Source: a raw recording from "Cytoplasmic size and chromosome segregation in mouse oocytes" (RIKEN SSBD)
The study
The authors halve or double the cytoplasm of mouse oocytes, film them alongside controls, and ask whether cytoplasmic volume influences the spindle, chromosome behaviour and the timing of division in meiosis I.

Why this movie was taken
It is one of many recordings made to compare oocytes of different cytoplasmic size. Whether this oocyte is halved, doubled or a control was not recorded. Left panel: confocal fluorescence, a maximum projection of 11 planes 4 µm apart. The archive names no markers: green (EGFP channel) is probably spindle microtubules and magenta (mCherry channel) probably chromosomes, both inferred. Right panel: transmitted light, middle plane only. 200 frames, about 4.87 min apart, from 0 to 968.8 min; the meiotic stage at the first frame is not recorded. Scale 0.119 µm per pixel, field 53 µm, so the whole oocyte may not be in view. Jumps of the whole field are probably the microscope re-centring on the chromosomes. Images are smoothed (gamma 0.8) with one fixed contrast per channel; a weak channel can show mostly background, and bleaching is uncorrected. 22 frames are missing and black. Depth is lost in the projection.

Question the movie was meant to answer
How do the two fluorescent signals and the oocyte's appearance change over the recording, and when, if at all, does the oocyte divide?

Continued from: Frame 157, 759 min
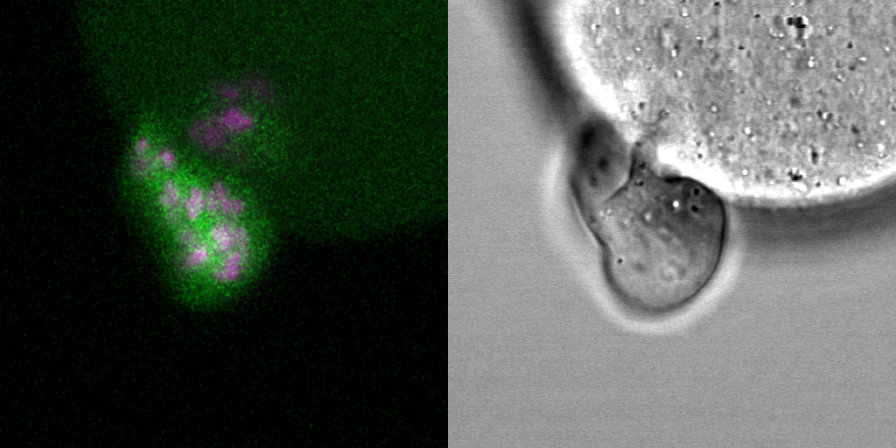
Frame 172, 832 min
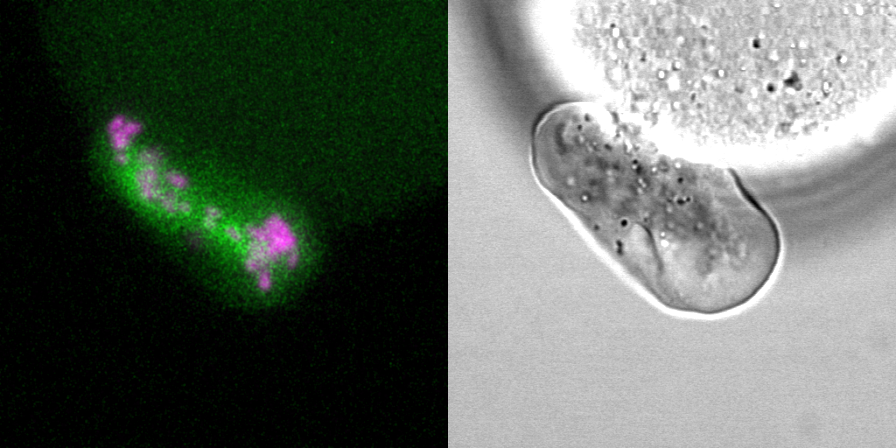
The polar body is stretching along the oocyte surface, and its chromosomes are drawing into clumps at opposite ends of a microtubule band. It becomes a smooth-sided cell roughly 35 by 14 µm. By 798 min a dense clump occupies each end; both become more prominent by 832 min, about 22 µm apart, with smaller chromosomes strung along the band between them. The band stands out clearly from the rest of the polar body, and another oocyte in this dataset builds a bipolar spindle inside its polar body, so a spindle attempting an anaphase-like separation is plausible. Stretching of the whole cell and chromatin clumping, perhaps in early degeneration, explain the pattern as well. Scattered intermediates argue against orderly segregation, and I cannot resolve sister chromatids.

The internal fold shortens to a remnant between 798 and 832 min, so cleavage was not completed; a reversible surface crease or an unstable partial furrow would both fit.

The oocyte's chromosomes are in view through 769 min as an approximately 10 µm cluster with microtubules, supporting the idea that they had left the imaged depth. They are almost gone again by 774 min while the polar body stays imaged, so metaphase II assembly remains undetermined.

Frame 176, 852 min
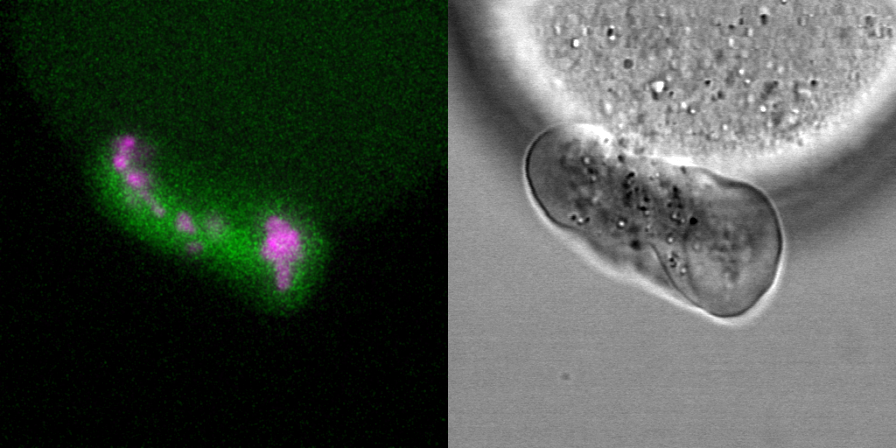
The polar body's chromosomes are regrouping unevenly, which weakens the idea of an orderly anaphase-like separation. By 852 min the clump at one end is compact, but the clump at the other has given way to a string of separate chromosomes curving along the outer side, trailing toward a few near the middle. The two ends remain 21 to 22 µm apart, so the chromosomes are not being driven further apart.

The microtubule band has dimmed and lost sharpness, but it can still be followed along the outer side beneath the chromosome string. Partial depolymerisation or a change of depth could each explain this, and with the preceding frames missing a single time point cannot separate them. Motors on the remaining microtubules, cortical contraction and cytoplasmic flow could all be moving the chromosomes.

The fold has lengthened again to the outer edge, beside a shallow indentation, and a smooth, granule-poor lobe now holds the compact clump. This recurrence fits an unstable cortical crease, a partial furrow or fragmentation. The oocyte's chromosomes remain out of view.

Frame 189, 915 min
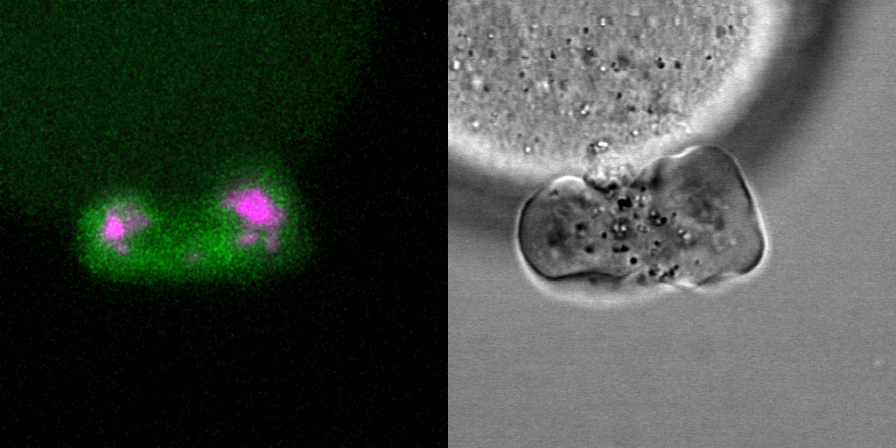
The polar body is becoming two-lobed and its chromosomes are sorting into a clump in each lobe, though it has not clearly divided. The string I described at 852 min proved temporary: its end gathered into a compact clump by about 871 to 886 min, while chromosomes near the middle moved toward the larger clump, leaving only a faint signal between them by 915 min.

The microtubule band along the outer side sharpened again at 862 to 871 min, to about its strength at 832 min, so its dimming at 852 to 857 min was brief. It was brightest beside the larger clump, where the middle chromosomes were heading, which makes transport along microtubules plausible; it then faded by 901 to 915 min. However, the clumps steadily approach, from about 21 to 17 µm apart, as the polar body shortens to roughly 30 µm, so spindle elongation is not driving them. Cortical contraction and chromatin clumping remain likely.

An indentation deepens on the oocyte-facing side, and granules crowd the middle, away from the chromosome-bearing lobes. The earlier fold no longer crosses the cell, so any furrow is partial, and fragmentation remains possible. The oocyte's chromosomes are still out of view.

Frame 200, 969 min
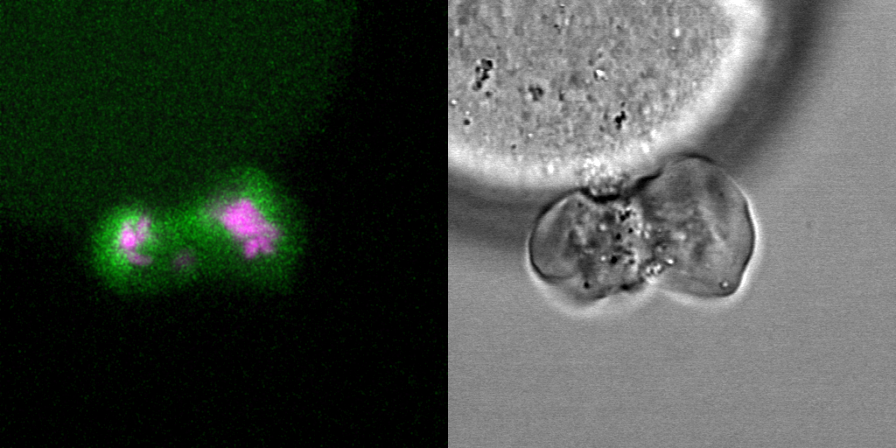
The polar body is pinching more deeply between its two chromosome-bearing lobes, as a fragmenting cell would, but it has not visibly separated by the end of the recording. The indentation facing the oocyte is joined from about 940 to 949 min by a notch on the outer side, so the waist tightens to about 10 µm with granules crowded along it. This probably reflects actomyosin contraction.

Microtubules no longer form the outer band and instead surround each clump, brightest in the smaller lobe. The clumps still approach, from about 17 to 14 µm apart, and a small chromosome signal persists between them. All this argues against a spindle-driven second anaphase, and the chromosomes remain compact.

At 930 and 935 min a microtubule-rich patch with faint chromosome signal enters the field edge within the oocyte's outline, and its margin returns weakly at 944 min. It is probably the oocyte's own meiosis II chromosomes with their microtubules, but too little is in view to show two poles, so metaphase II remains unconfirmed. The oocyte's one visible division began at about 565 to 570 min.

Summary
A fully grown oocyte holds its paired chromosomes in a large nucleus until rising Cdk1 activity, known from other work, triggers breakdown. Here the nucleolus was intact at 15 min and gone by 19 min. Microtubules, inferred from the EGFP channel, then assembled around the condensed bivalents, forming a mass that was elongated at 73 to 92 min, moved away from the cortex, and looked round from about 141 to 341 min with jostling chromosomes over its surface. It lengthened at 351 to 370 min and was clearly bipolar by 453 min, with four or five bivalents stranded at one pole. The spindle then lay about 17 µm from the nearest visible outline, moved to the opposite side and reached the cortex by about 531 min, still misaligned. Chromosome sets separated from 565 to 570 min, and the cortex bulged over both. By 589 to 604 min one bulge was resorbed and the other probably became the polar body, its neck pinching around the midzone (609 to 628 min). Most remaining microtubule signal ended up in the polar body (677 min). The oocyte's chromosomes gathered around a new microtubule ball at 691 min, probably starting meiosis II, then mostly left view. The polar body stretched and became two-lobed by 969 min.

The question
The movie answers this partly. Its clearest answer is timing: chromosome separation began at about 565 to 570 min, roughly 9 h after nuclear breakdown (15 to 19 min), and a polar body was being extruded by 584 to 609 min. Another oocyte in the dataset took about 6.6 h and a third had not divided after 13 h, so timing varies widely. The microtubule signal changed from diffuse (0 min) to a round mass (248 min), bipolar spindle (453 min), midzone (609 min) and signal largely confined to the polar body (677 min). Chromosomes changed from perinucleolar chromatin to individual bivalents, then two sets. Transmitted light shows nucleolar loss and polar body formation. Marker identities are inferred, and abscission, accurate segregation and metaphase II are unproven. The visible outline fits a circle about 65 µm across, but its widest plane may lie outside the imaged depth and the other oocytes measure similarly. With cytoplasmic size unrecorded, this oocyte cannot show a volume effect.

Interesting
1. Anaphase began although a group of bivalents had stayed at one pole until at least 531 min, and chromosomes were still scattered at 555 min. Rare misaligned bivalents are tolerated (PMC3898714), yet a single bivalent can delay anaphase in a halved oocyte (PMC3220673). The checkpoint may have weakened or been satisfied by incorrect attachments. I am fairly sure of the misalignment, but not of the cause. Mad2 and kinetochore imaging, checkpoint inhibition and chromosome counts in the egg would test this.

2. After division, microtubule-marker signal was much stronger in the polar body than in the oocyte (677 min). The midzone may partition unequally, or a closed bridge may trap unbound marker. The asymmetry is clear, but its cause is uncertain. Photobleaching or photoactivating the marker across the neck, with a midbody marker, would separate these.

3. The polar body's chromosomes dispersed along a microtubule band, then collected in two lobes while the clumps moved closer together (832 to 969 min). Another oocyte in the dataset builds a bipolar spindle in its polar body, so microtubule transport may help sort the chromosomes here. The approach of the clumps suggests contraction and fragmentation more than a second anaphase, with moderate confidence. Brief microtubule depolymerisation, myosin inhibition, centromere labels and a cell-death reporter would test it.

